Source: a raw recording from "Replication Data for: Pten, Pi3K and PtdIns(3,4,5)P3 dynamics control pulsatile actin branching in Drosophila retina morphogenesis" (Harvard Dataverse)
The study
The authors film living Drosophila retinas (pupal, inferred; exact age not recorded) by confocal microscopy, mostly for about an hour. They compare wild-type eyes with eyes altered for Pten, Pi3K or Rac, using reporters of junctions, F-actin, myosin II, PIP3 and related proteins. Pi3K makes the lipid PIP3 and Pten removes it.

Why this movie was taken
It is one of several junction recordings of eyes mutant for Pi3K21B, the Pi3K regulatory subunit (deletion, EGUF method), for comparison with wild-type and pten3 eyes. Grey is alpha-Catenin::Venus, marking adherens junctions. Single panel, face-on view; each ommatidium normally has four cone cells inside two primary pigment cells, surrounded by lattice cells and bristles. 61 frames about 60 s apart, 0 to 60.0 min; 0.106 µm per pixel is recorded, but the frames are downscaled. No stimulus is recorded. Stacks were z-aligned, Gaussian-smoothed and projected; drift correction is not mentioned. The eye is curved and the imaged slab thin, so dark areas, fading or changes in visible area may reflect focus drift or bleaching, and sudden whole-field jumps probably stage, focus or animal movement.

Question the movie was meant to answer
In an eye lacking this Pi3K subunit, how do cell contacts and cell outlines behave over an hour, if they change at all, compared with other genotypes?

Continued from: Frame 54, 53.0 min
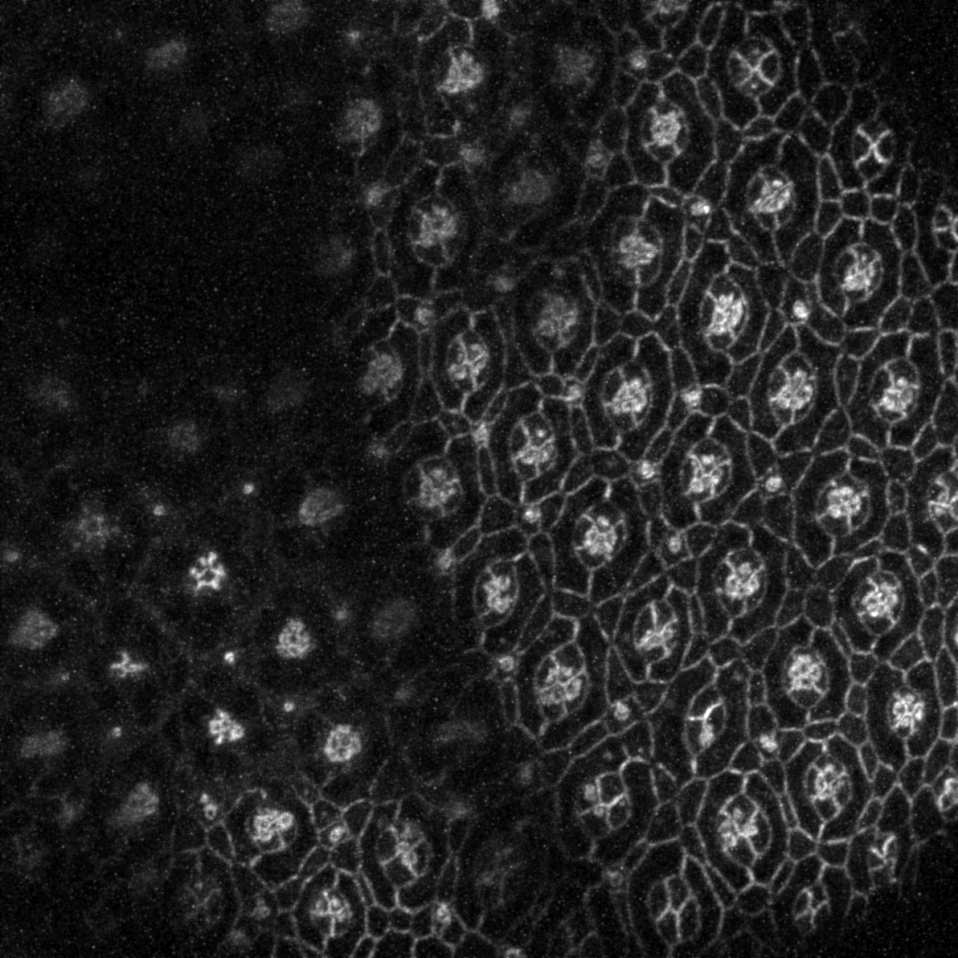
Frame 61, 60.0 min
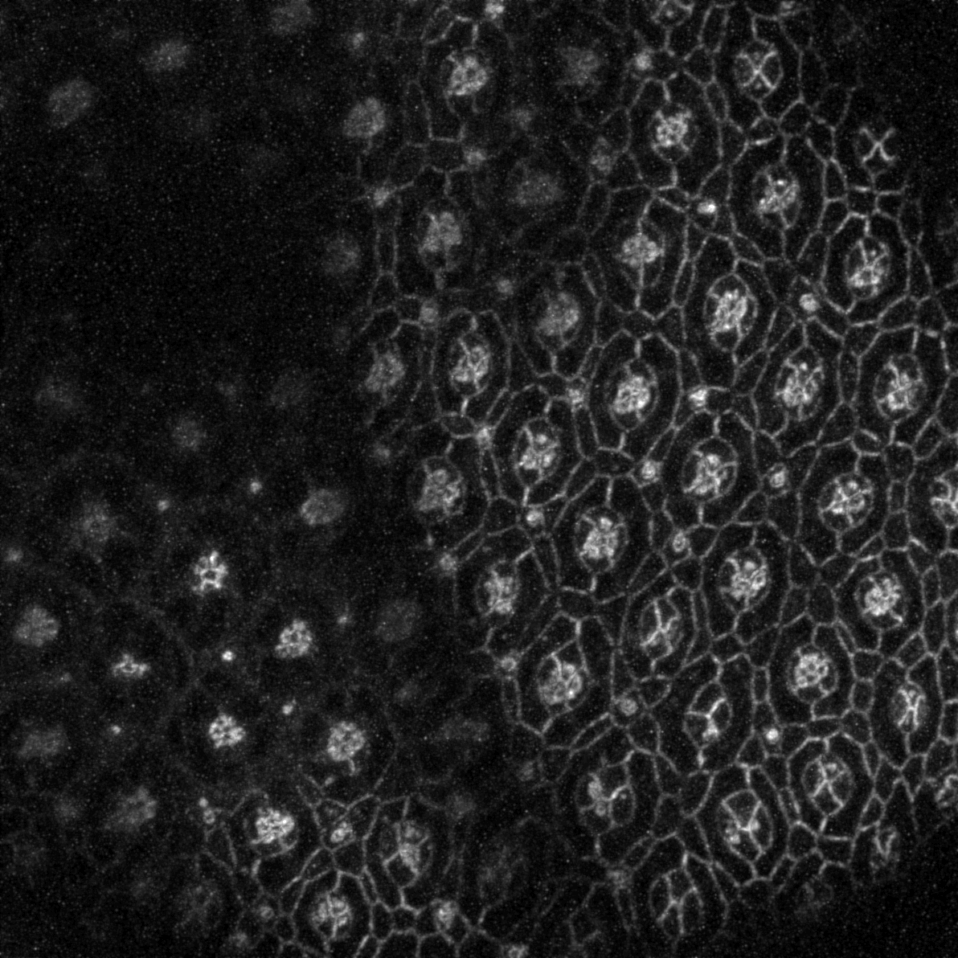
The retina ends the hour with its ommatidia intact and its lattice slightly changed. Primary cells still enclose their quartets, the two sites where lattice cells left the surface remain closed, and the earlier lattice exchange has lasted about 40 minutes. Near the upper margin, the short new border between a lattice cell and a primary cell is still present, which supports a second exchange, though its junction remains faint. In this mutant, then, adhesion stays continuous while individual lattice cells are removed and reposition. Whether the frequency of these events, or the size of contact fluctuations, is abnormal needs measurements against age-matched wild-type and pten3 eyes.

Cone-cell contacts re-emerge at about 58-59 minutes in several lower-right ommatidia, where rosettes or lobed clusters give way to crosses. Meanwhile, outlines at the upper-right margin fade, and faint primary outlines surround some rosettes on the dim side. These opposite changes fit another shallower cut through the domed eye. Such repeated reversals argue that cone cells kept their places rather than rearranging.

The Y-shaped quartet shows its three arms without a fourth contact, so three cone cells remain likely but unproven.

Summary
The retina is a junctional sheet in which α-Catenin couples cadherin adhesion to actin. Two primary pigment cells wrap each cone-cell group, and lattice cells and bristle groups fill the space between ommatidia. In other work, lattice cells sort to maximise contact with primary cells and surplus ones die by apoptosis (PMC1950886); Pi3K-made PIP3 could tune the contractile and protrusive forces involved.

In this mutant the ommatidia were assembled at 0 min and persisted to 60 min, but the lattice was still being refined. Two cells shrank and left the junctional surface: a small one beside a bristle group by about 15 min, and a narrow lattice cell between two ommatidia by about 36 min. Neighbours sealed each site. One neighbour exchange passed through a four-cell vertex at about 4-16 min, opened at about 18-22 min and lasted; a second probably began near the upper margin at about 48-50 min. From about 8 to 29 min, probable photoreceptor junctions increasingly overlay the cone-cell crosses; some crosses returned by 37-45 min, at least one was covered again by 53 min, and several returned after about 58 min. These reversals, with stable primary outlines, fit shifts in slab depth or tilt better than cone-cell rearrangement. Overall signal fell by about a quarter, probably through bleaching with some focus change.

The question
The movie answers this partly. Without Pi3K21B, contacts remain continuous, yet lattice outlines are not static: single cells change area by half or more, two are lost, and at least one exchange is completed. Both losses are gradual, leave a closed seam, and stay closed when the slab later moves shallower, so focus does not explain them. Primary outlines keep their arrangement. The movie cannot show whether fluctuations, loss or exchange are more or less frequent than in wild-type or pten3 eyes. That needs contact lengths, cell areas and event counts tracked in every frame, in several age-matched eyes, excluding regions that lose focus.

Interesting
First, two cells leave the surface in one hour. I am confident they go, but not that they die: nothing reports apoptosis, and the one beside the bristle could belong to the bristle group. A caspase reporter with deeper stacks would decide, and counts in matched wild type would show whether Pi3K loss alters the rate.

Second, lattice cells lie side by side in places for the whole hour. A wild-type eye from the same set has a more nearly single-file lattice, but another Pi3K21B eye and a pten3 eye also show side-by-side cells, and ages are unrecorded. Youth and mutant delay are therefore both possible; longer, age-matched movies would separate them.

Third, one ommatidium keeps a Y-shaped junction, suggesting three cone cells. I am moderately sure of the Y but not of the missing cell; full-depth stacks with a cone-cell marker such as Cut, counted across genotypes, would test it.

Fourth, photoreceptor-like rosettes repeatedly share the projection with cone-cell contacts. The wild-type eye also shows rosettes centrally and crosses at its margin, as a flat slab through a dome would give. Slab depth is the likely main cause, but slight photoreceptor movement is possible; unprojected stacks would decide.

